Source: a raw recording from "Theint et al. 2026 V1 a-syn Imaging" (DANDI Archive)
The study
Lewy body dementias involve alpha-synuclein aggregates in cortical neurons and impaired visual perception. Thy1-jRGECO1a mice received alpha-synuclein pre-formed fibrils, which seed aggregates, or a control solution in primary visual cortex (V1), and were imaged awake through a cranial window over the following months.

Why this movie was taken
It is one of many recordings made to compare spontaneous and visually evoked activity. Mouse 271, awake and head-fixed, 7 months after injection; the file does not say which injection. Two-photon imaging of upper-layer V1, depth not given. jRGECO1a brightens when neurons and their processes fire; it does not report aggregates. Left: fluorescence. Right: rise above each pixel's 30th percentile in this clip (black 0%, white +68%), with flickering photon noise. By protocol, gratings in one of 8 directions were shown to the opposite eye for 1 s, with 3 s of gray between; onsets and directions are not in the file. The clip is 59.6 s from a longer 10 Hz recording, 4 raw frames averaged per frame (about 0.4 s). Pixels are 1.1 µm. Frames were rigidly aligned and smoothed; motion in depth and bleaching are uncorrected.

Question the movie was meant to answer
Which cells or processes change brightness during grating viewing, when, and how strongly?

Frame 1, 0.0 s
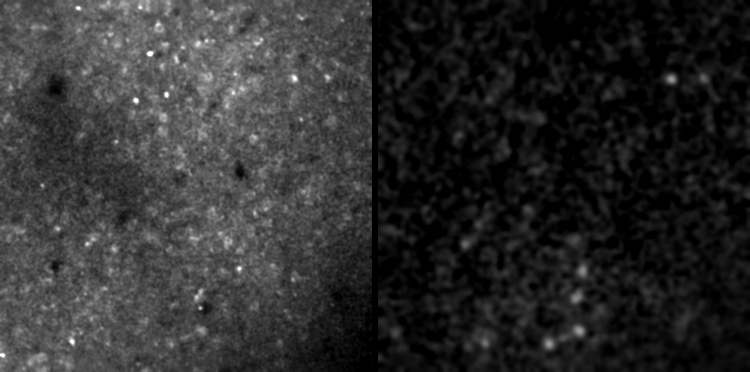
The tissue is upper-layer primary visual cortex of an awake mouse, where excitatory neurons sit in a dense felt of dendrites and axons. In these mice the Thy1 promoter drives jRGECO1a mainly in projection neurons. When a neuron spikes, calcium enters through voltage-gated channels, binds the sensor and brightens it; as calcium is pumped out the signal falls quickly, with a half-decay of about 110–180 ms in Thy1-jRGECO1a V1 (PMC6181368). At 0.4 s per frame, a burst that simply stops can therefore lose most of its rise in one step. In mouse V1, many neurons prefer particular grating directions, so each 1 s stimulus should recruit a different sparse subset, on top of spontaneous and movement-related firing. The study asks whether seeded alpha-synuclein changes this balance; this clip alone cannot tell.

Neuropil gives the diffuse glow, with faint rounded profiles that are probably somata. Small dark gaps are probably vessels, which lack sensor. The sharpest bright specks mostly show no matching rise, so they are better read as steady sources, perhaps dense sensor or autofluorescent granules, than as firing cells.

The network is now largely quiet: only a handful of small sites, one pair at the upper right and a loose group lower down, stand modestly above baseline. They could be somata or dendrites, and whether a grating is showing is unknown.

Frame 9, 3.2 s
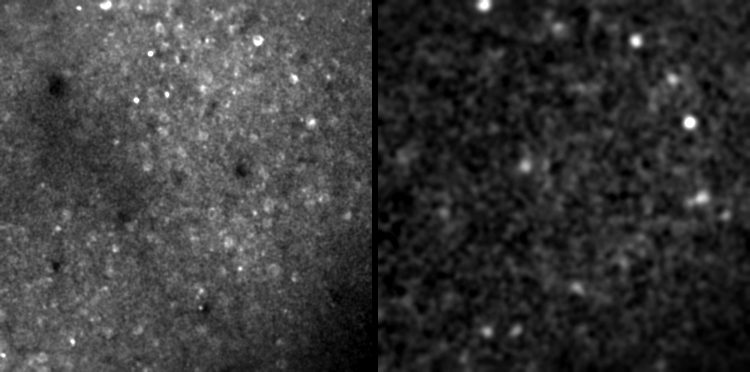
The cortex has moved from near-quiet into sparse, staggered firing, while the neuropil begins to rise with it. The cell beside the dark upper-left gap flares at 0.8 s and again, more strongly, at 1.6 s, when two other well-separated sites brighten too. By 2.0 s two of the three have dropped to a third of their rise or less and the third is dimming, as expected if short spike bursts load jRGECO1a with calcium that is then cleared. That third cell, near the top right, flares again at 3.2 s, and its bright rim around a darker centre marks it as a soma, because the sensor is largely kept out of the nucleus. A cell low in the tissue peaks at 2.4 s. A profile at the upper edge instead holds a strong rise from 2.4 s on, so not every turn is brief. The upper-right site raised at 0 s peaks at 2.8 s, and a cell below it has just risen past the +68% display limit.

Neuropil lifts by about 5% across the whole field at 3.2 s, so shared input is probably arriving. A grating may have recruited it, but movement or arousal fits equally well. Steady specks hold their brightness, which argues against a focus shift.

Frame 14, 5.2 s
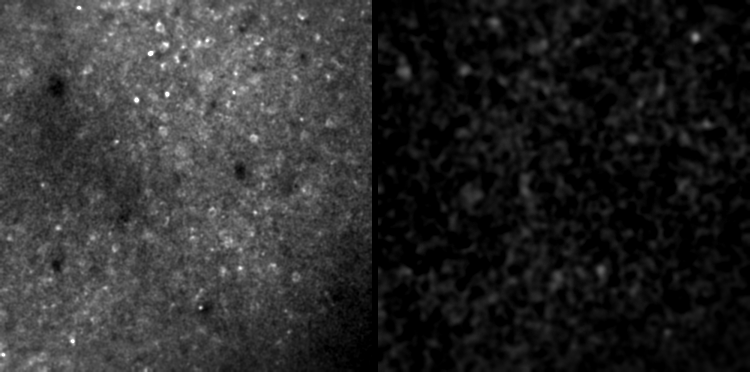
The network ends its bout of staggered firing with a strong field-wide rise in neuropil, then falls quiet. The cell that had passed the display limit is still high at 3.6 s but keeps only about a fifth of that rise at 4.0 s, as expected when calcium is cleared without further spikes. The site above it flares again at 3.6 s, probably from a second burst, and is roughly halved by 4.0 s. A profile at the upper edge stays raised until about 4.4 s, some 2 s in all, suggesting sustained firing, while several others, two of them low in the field, brighten only briefly at 4.0 s.

That moment is the most widely shared activity so far: neuropil stands roughly 12% above its usual level in every part of the field and about a dozen sites are bright together. It ebbs through 4.8 s and drops abruptly by 5.2 s. Neuropil pools many dendrites and axons, so shared input, visual or state-related, probably drove the rise. The steady specks and the dark vessel gaps keep their contrast throughout, so the swing is better read as activity than as tissue moving in depth.

Bursts spread over more than 2 s do not match a single 1 s grating response well.

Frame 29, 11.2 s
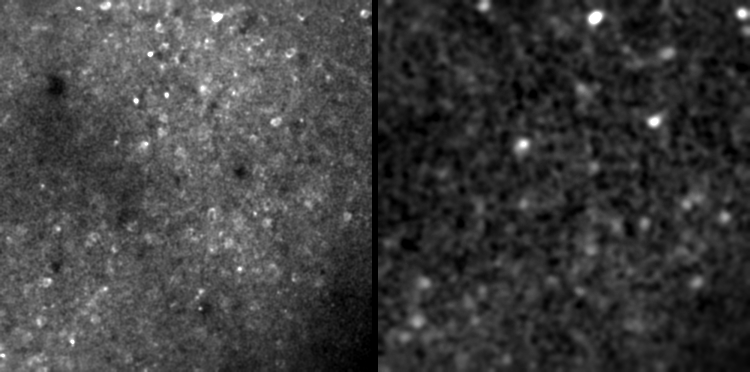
The network passes from scattered single-cell firing through a lull into its broadest activity since 4.0 s, probably because a common drive again reaches many neurons. A right-hand cell bursts at 5.6 s and the upper-right cell at 6.0 s. At 6.4–7.2 s few cells fire: one at the upper edge stays bright throughout and is less than half as bright by 7.6 s, a second top cell peaks at 6.8 s, and a lower-left cell loads jRGECO1a strongly only at 7.2 s. By 9.2 s nearly all are at baseline. One upper-right cell bursts alone at 10.0 s, neuropil follows at 10.4 s, and by 11.2 s several separated cells are bright, three near or at the display limit. One lies about 13 µm from the cell that fired at 10.0 s and has since faded, so close neighbours take turns. The upper-edge and lower-left cells rise again, but weakly.

Neuropil stands about 9% above its usual level at 11.2 s, less than at 4.0 s. A grating, or arousal with movement, could recruit cells and neuropil together. No comparable rise appears at 8.0 s. The neuropil lows at 5.2 and 9.2 s are 4.0 s apart, as the stimulus cycle would be, but two lows prove nothing.

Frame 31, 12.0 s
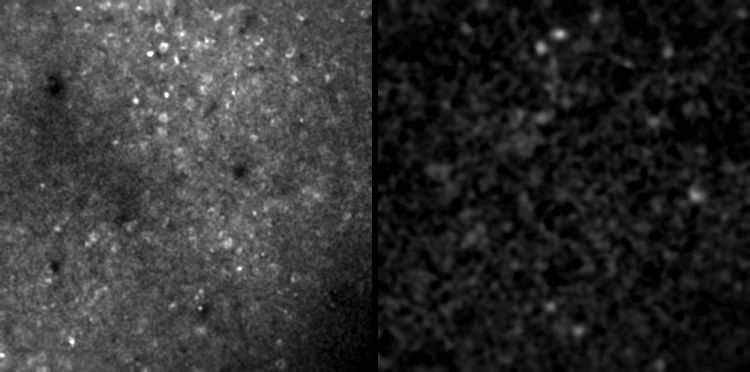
The broad burst breaks up and the network drops back to sparse activity, probably because the shared drive ends and calcium is cleared. The cells do not stop together. By 11.6 s the top cell, one at mid-right and the top-right corner cell have all dimmed, while the left-central cell stays near the display limit and a top-right soma, only modestly raised before, flares. By 12.0 s nearly all are close to baseline; one cell toward the right edge remains modestly raised, and two neighbours near the top have brightened.

Neuropil falls across the field over the same steps. The left-central cell keeps only about an eighth of its rise after 0.4 s, which is what jRGECO1a does in Thy1 mice when spiking stops: its half-decay is 110–180 ms (PMC6181368). The flaring soma, down to about a third at 12.0 s, may still be spiking a little. Steady specks and vessel gaps keep their contrast, so there is no need to invoke a depth shift for this collapse. The simplest reading is that most of these bursts end within the same half second.

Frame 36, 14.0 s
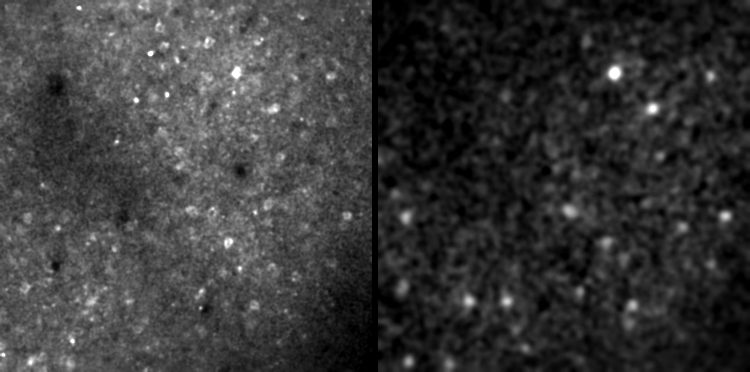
The network goes from near silence into a new wave of firing, recruited in steps. At 12.4 s only one cell near the top-right corner stands out. At 12.8 s two cells in the upper right, about 60 µm apart, load with calcium, and the cell beside the upper-left gap rises weakly with them; a lower-left soma peaks at 13.2 s. At 14.0 s the upper of the two right-hand cells flares again, a second burst, and a nearby soma goes from near baseline to the display limit within 0.4 s. About ten other cells rise more modestly.

Neuropil sinks field-wide at 13.6 s and rebounds by about 13% at 14.0 s, consistent with shared input lapsing and returning. Steady specks keep their brightness through both steps, and the ringed somata that become distinct are among the sites that rise, so this reads as firing rather than a change of focus.

The neuropil lows at 5.2, 9.2 and 13.6 s lie 4.0–4.4 s apart, which fits the 4 s stimulus cycle better than the scattered bursts do. Without onset times a grating response is still a guess.

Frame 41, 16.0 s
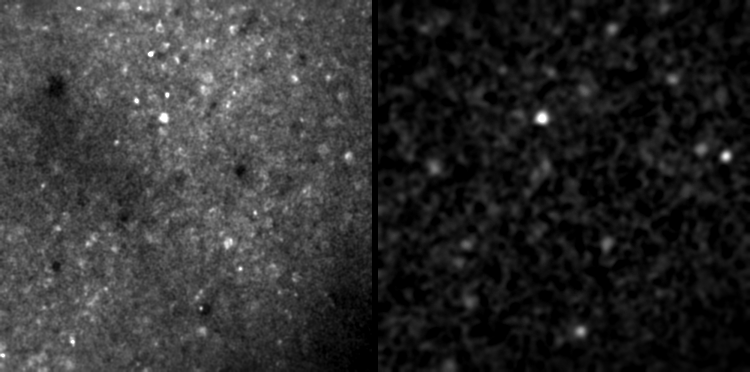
The network hands activity from one set of neurons to another, then thins to a few cells. The brightest soma at 14.0 s is down to about half by 14.4 s, with a faint streak above it, perhaps its dendrite, and is at baseline by 14.8 s. A burst that stops, followed by normal calcium clearance, accounts for this.

A lower-central soma holds a strong rise from 14.4 to 15.2 s, and a soma near the top right flares only at 14.8 s. A left-of-centre cell starts rising then, reaches the display limit at 15.2 s and holds to 16.0 s. Both held rises suggest sustained spiking, since the sensor alone would fade within half a second. A right-hand soma peaks at 15.2 s and dims by about half at each step over 0.8 s, slower than sensor decay, so its spiking probably tapers; by 16.0 s another cell about 30 µm away is bright.

Neuropil dips at 14.4 s, rises at 15.2 s with faint thread-like processes, then falls. Two peaks 1.2 s apart fit a single grating response loosely at best; fluctuating arousal, or a response to both the start and the end of a stimulus, remains possible.

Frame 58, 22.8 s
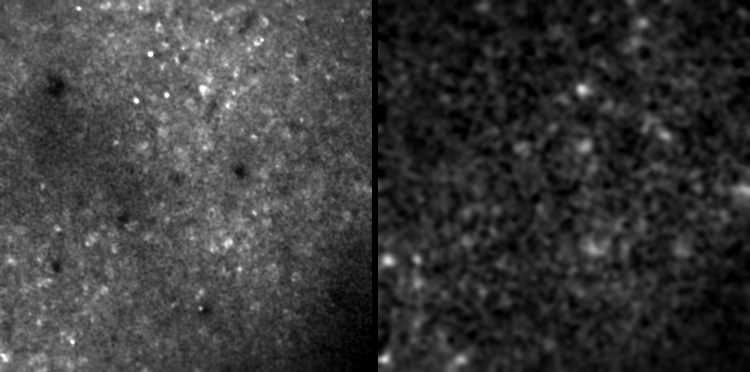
The network falls almost silent twice, recovering briefly each time, then shifts to weaker activity spread over many cells and the neuropil. By 17.2 s the cells active at 16.0 s, including the left-of-centre one, are near baseline. Neuropil and several cells, among them the repeatedly active upper-right one, rebound at 17.6 s. At 18.4 s one cell at the upper edge loads jRGECO1a to the display limit while neuropil stays low, so a single neuron can burst without broad local recruitment. It has lost most of its rise by 18.8 s, the deepest neuropil low so far. A soma near the top brightens at 19.2 s and is only faintly raised at 20.4 s.

Neuropil sinks again to a low at 21.2 s, jumps field-wide at 21.6 s, dips at 22.0 s and climbs to 22.8 s. A left-edge cell peaks at 21.6 s and again at 22.4 s, staying raised between, so it probably fires repeatedly. The upper-edge cell also returns at 22.4 s. Shared visual or arousal-related input could drive this.

The lows at 13.6, 17.2 and 21.2 s follow each other by 3.6–4.0 s, which adds weight to the 4 s cycle, although the extra low at 18.8 s does not fit it.

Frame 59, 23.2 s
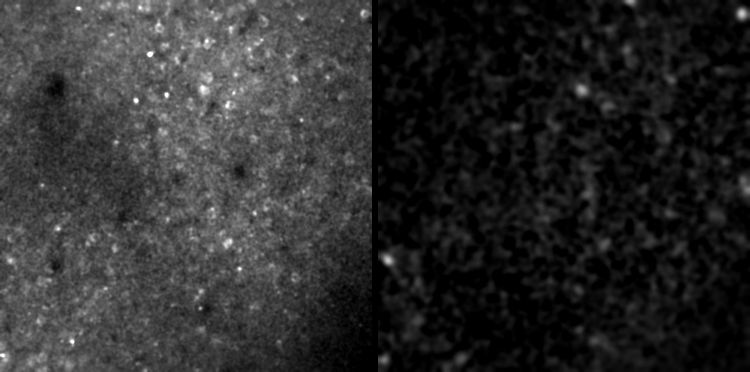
The network drops out of its broad, weak activity within 0.4 s, leaving a few separately active cells, probably because shared drive ends while some neurons keep spiking. Neuropil falls by about 6% across the whole field, and the crescent-shaped site low in the centre, perhaps the rim of a soma, goes with it, as do most of the weak lower-left sites. The left-edge cell and one in the upper middle stay clearly raised, while a right-edge cell dims only partly. A soma in the top-right corner strengthens to about +50%, and a site at the upper edge brightens too, so firing is being handed on as the general signal sinks.

The speed of the neuropil loss is not surprising: jRGECO1a in Thy1 mice halves in well under 0.2 s (PMC6181368), so a shared input that stops should vanish within one frame. For the same reason, the cells that stay bright are probably still spiking rather than merely holding calcium. Vessel gaps keep their contrast. Nothing here alone ties the cells' firing to a grating.

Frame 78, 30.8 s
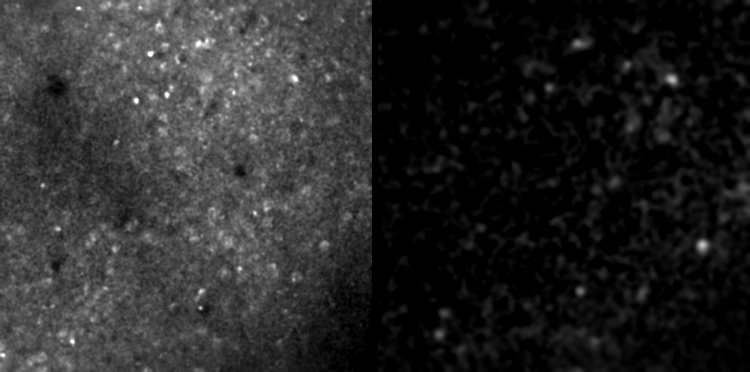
The network sinks into its deepest lull yet, then returns to firing cell by cell, with neuropil following. By 24.4 s the corner and left-edge cells are at baseline and the upper-middle one is not clearly raised. Activity comes back for a moment at 24.8 s, when the cell beside the dark upper-left gap, a left-of-centre cell and several others rise with the neuropil. At 25.6 s almost nothing stands above baseline and neuropil is about 12% below its usual level everywhere, while the steady specks stay as bright as ever, so shared input has probably been withdrawn.

By 27.2 s the upper-left cell has built up to the display limit and others brighten while neuropil is still fairly low. At 28.0 s neuropil rises field-wide with strong bursts at the upper edge and lower left; at 28.4 s the upper-left cell is quiet and a left-of-centre cell flares instead. An upper-middle cell active at 26.8–27.2 s fires again at 29.6 s. By 30.8 s neuropil has fallen; an upper-right cell has strengthened since 29.6 s and a lower-right soma is newly bright.

The lull follows the one at 21.2 s by 4.4 s, near the stimulus cycle. The turnover afterwards lasts over 3 s, longer than one grating, so spontaneous or arousal-related firing probably contributes.

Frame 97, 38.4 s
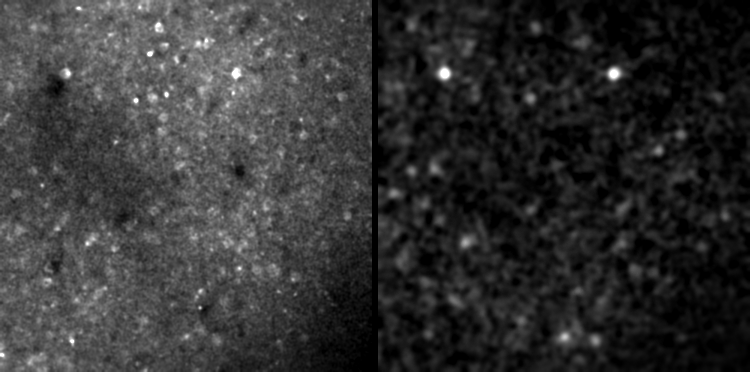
The network keeps passing activity between small sets of cells, falls almost silent, then restarts with two strongly firing neurons. The two cells active at 30.8 s are quiet by 32.0 s as another on the right brightens, and that cell is up again at 34.4 s. From 32.8 to 34.0 s the cell beside the dark upper-left gap fires strongly with peaks at 32.8 and 33.6 s, joined by a top-right cell at first and by one in the lower right; by 34.4 s other cells, including one at the lower edge, have replaced them.

The timing is telling. The upper-left cell's double flare comes 32 s after its double flare at 0.8 and 1.6 s, and the top-right cell also repeats. Eight directions shown every 4 s take 32 s, so these cells are probably answering the same grating again in a repeated order.

Neuropil rises field-wide at 36.0 s, collapses by 37.2 s and bottoms at 38.0 s, about 12% below its usual level, with steady specks unchanged. At 38.4 s the upper-left cell flares again alongside one in the upper middle, both at the display limit. That burst has no counterpart 32 s before, so spontaneous or arousal-related firing is probably mixed in.

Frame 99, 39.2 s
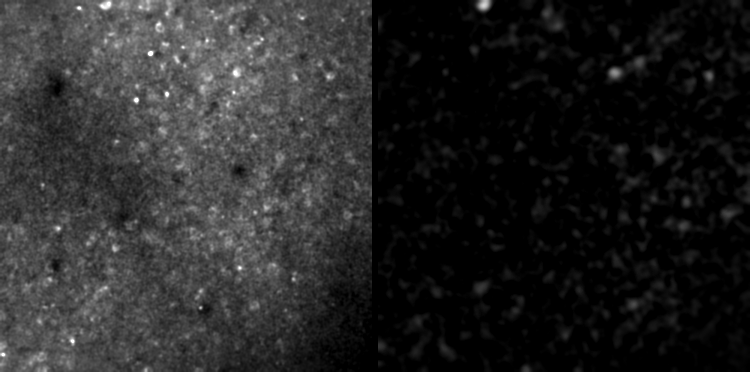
The network falls back towards silence, with one new neuron firing as the pair active at 38.4 s stops. Both of those cells drop from the display limit to a weaker rise by 38.8 s, probably because their bursts end together and calcium is cleared. They then diverge: the upper-left cell is near baseline by 39.2 s, while the upper-middle one stays modestly raised. Since jRGECO1a alone would have faded by then, a few further spikes probably hold it up. Meanwhile a cell at the upper edge appears at 38.8 s and strengthens by 39.2 s, so it loads jRGECO1a while its neighbours are mostly quiet.

Neuropil sinks in two steps, ending lowest on the left and keeping a faint rise on the right, as withdrawal of shared input would produce. The drop in the two bright cells is no faster than the sensor's own decay in these mice, and steady specks and vessel gaps are unchanged, so no focus shift is needed to explain it. Nothing here by itself marks a grating response.

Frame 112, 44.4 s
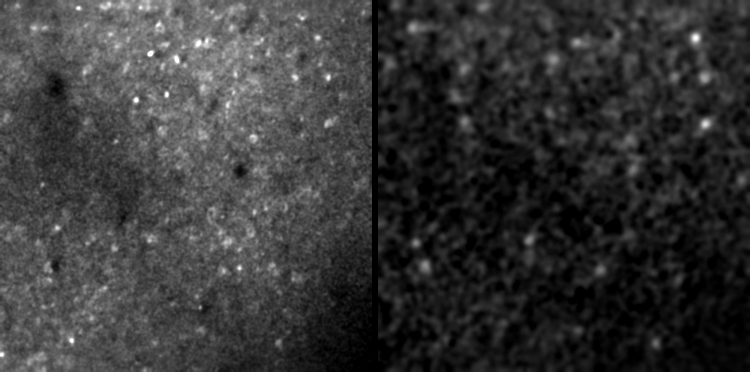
The network gives a brief, broad burst, sinks into near silence, and is recruited again in fits, probably as shared input arrives, lapses and returns. At 40.0 s neuropil rises and several separated cells load jRGECO1a, including one in the upper middle and one right of centre. By 40.8 s these are near baseline and two upper-left cells are raised instead; at 41.2 s a lower-edge cell fires alone, and at 41.6 s almost nothing stands out. Half a dozen scattered cells flare for a single frame at 42.0 s and are mostly gone at 42.4 s. The upper-middle cell fires again at 43.6 s with a lower-left one, but both have faded by 44.4 s, when two upper-right cells approach the display limit and neuropil lifts field-wide.

The low at 41.2–41.6 s follows that at 37.2–38.0 s by about 4 s, and the neuropil peaks at 36.0, 40.0 and 44.4 s keep the same step, so the stimulus cycle is now plainly a good fit. The top-right cell of the pair rising at 44.4 s also rose at 12.4 s, 32 s earlier, as a repeated direction would have it.

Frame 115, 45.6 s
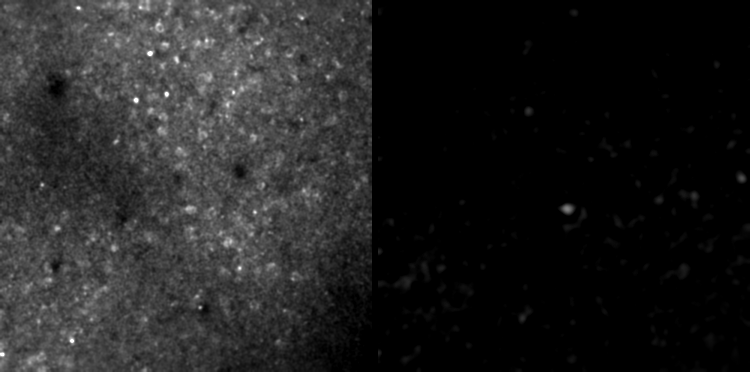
The network replays a sequence of cells it fired half a minute ago, then drops almost to silence. One of the two upper-right cells is at or near baseline by 44.8 s and the other is dimming, while a ringed soma nearby loads jRGECO1a to about the display limit and two cells below it also brighten. By 45.2 s these are mostly weak, but a lower-left soma, raised since 44.4 s, peaks beside its dark gap, and a small upper-left group brightens. At 45.6 s only one central soma stands moderately raised.

Much of this order matches 12.4–14.0 s: the top-right cell first, then the same two cells below it at 12.8 s, the lower-left soma at 13.2 s and the central soma at 14.0 s. The repeat after about 32 s, the time eight directions need, makes it probable that the same grating recruited the same cells. The ringed soma at the limit is an exception, having flared at 11.6 and 14.8 s.

Neuropil sinks field-wide in two steps to below baseline, about 4 s after the last low. The low vessel and steady specks keep their contrast, so this is better read as shared input ending than as movement in depth.

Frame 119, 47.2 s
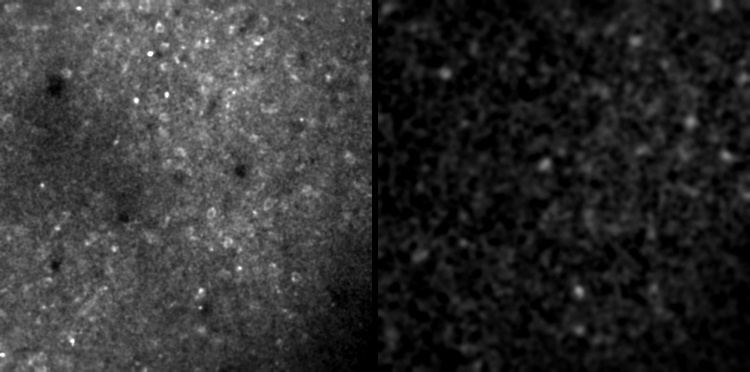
The network climbs out of silence by a slow, field-wide rise in neuropil rather than by strong bursts, probably because weak shared input builds up across many dendrites and axons. Neuropil strengthens at each step from 46.0 to 47.2 s, about 10% in all from the low at 45.6 s, while no cell reaches the display limit. The central soma fades as this happens, weaker at 46.0 s and nearly gone by 46.4 s. That suits the end of a real burst.

Modest firing is handed on meanwhile. One cell near the top is raised at 46.4–46.8 s, then a ringed neighbour from 46.8 to 47.2 s. By 47.2 s a soma beside the low vessel has brightened, as has the cell beside the upper-left gap, probably the repeated burster again.

The dark vessel gaps keep their contrast through the climb, so the diffuse lift is better read as neuropil activity than as a change of focus. It rises in the part of the 4 s cycle in which earlier lifts rose, which fits visual drive, though onset times are still missing.

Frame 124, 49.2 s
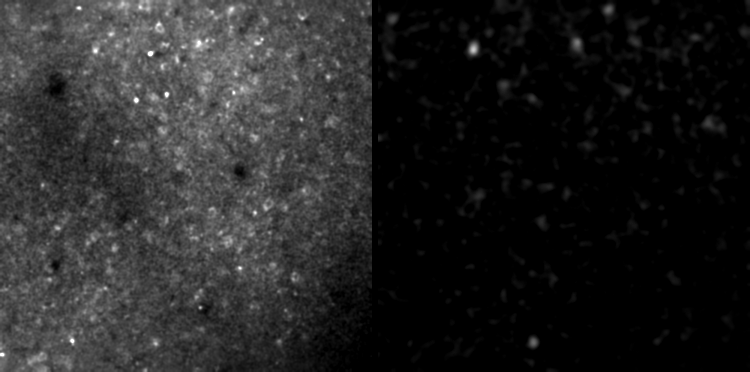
The network drops out of its diffuse rise, comes back for less than a second, then falls nearly silent, while one neuron fires strongly through the second rise. That cell, above and to the right of the dark upper-left gap, is modestly raised at 47.6 s and weaker at 48.0 s. It passes the display limit at 48.4–48.8 s, and is dimmer but still the brightest site at 49.2 s. The sensor fades faster than this, so spiking probably continues into the fall.

Neuropil collapses at 48.0 s, rebounds by 48.4 s and collapses again by 49.2 s. The soma beside the low vessel fades and returns with it, peaking again at 48.8 s. An upper-middle cell and one near the lower edge instead brighten as neuropil falls, so they probably fire separately.

Shared input may come and go. The steady specks keep their contrast across these swings, and the vessel gaps show no change in step with them, so depth movement is not their likely cause. The fall at 49.2 s comes 3.6 s after the last low and fits the stimulus cycle, while the extra dip at 48.0 s does not.

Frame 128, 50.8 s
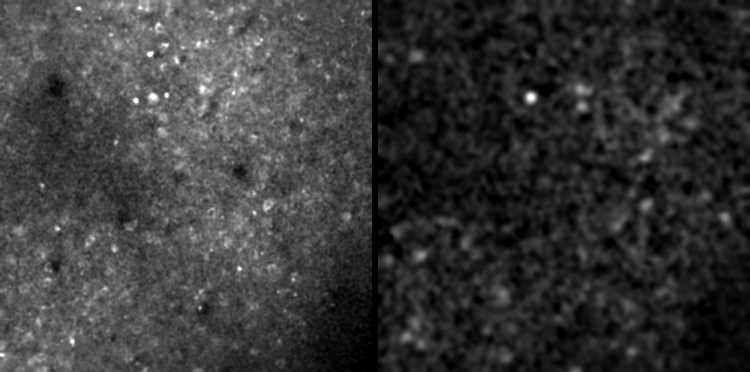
The network empties into the deepest lull so far, then is recruited again across the field within 0.4 s, probably as shared input is withdrawn and returns. The upper-middle cell, already rising, reaches about the display limit at 49.6 s over low neuropil, which supports the view that it fires separately. The earlier burster near the upper-left gap has mostly faded by then, consistent with calcium clearance.

By 50.0 s the upper-middle cell has lost most of its rise, as jRGECO1a should once spiking stops, and neuropil stands about 13% below its usual level everywhere; at 50.4 s only one central site is faintly raised. Neuropil then jumps by about a fifth across the whole field at 50.8 s. A soma between two steady specks loads to the display limit, having been modestly raised at 49.6 s, so it probably bursts twice. A close pair nearby and scattered sites on the right rise less.

The two specks beside that soma stay steady and the dark gaps keep their contrast through the jump, so it is better explained by many neurons and their inputs being driven together than by focus. The lull is deepest in the low part of the 4 s cycle, as in earlier cycles.

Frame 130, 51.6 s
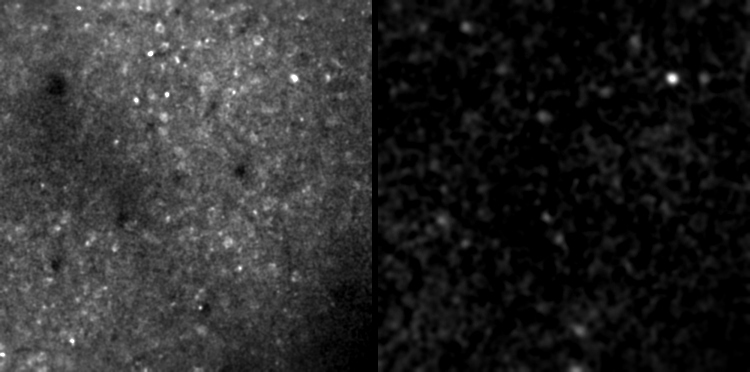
The network loses its brief field-wide recruitment and narrows to one strongly firing neuron, probably because shared input lapses while that cell bursts on its own. Neuropil falls in two steps, at 51.2 and 51.6 s. The soma between the two steady specks keeps only about a fifth of its rise after the first step, which matches the sensor's rapid decay once a burst ends. In the close pair nearby, the upper cell is still raised at 51.2 s while the lower is lost, so they do not stop together.

Meanwhile an upper-right cell rises modestly at 51.2 s and reaches the display limit by 51.6 s, with neuropil low. It sits where the repeatedly active upper-right cell fired at 0, 2.8–3.6, 6.0 and 17.6 s, so it is probably the same neuron. The event resembles the isolated burst at 18.4 s and suggests local spiking rather than broad drive. Two sites near the lower edge brighten only weakly.

The stepwise rise in one cell while neuropil sinks cannot be a general change of brightness or focus. Neither event alone identifies a grating response.

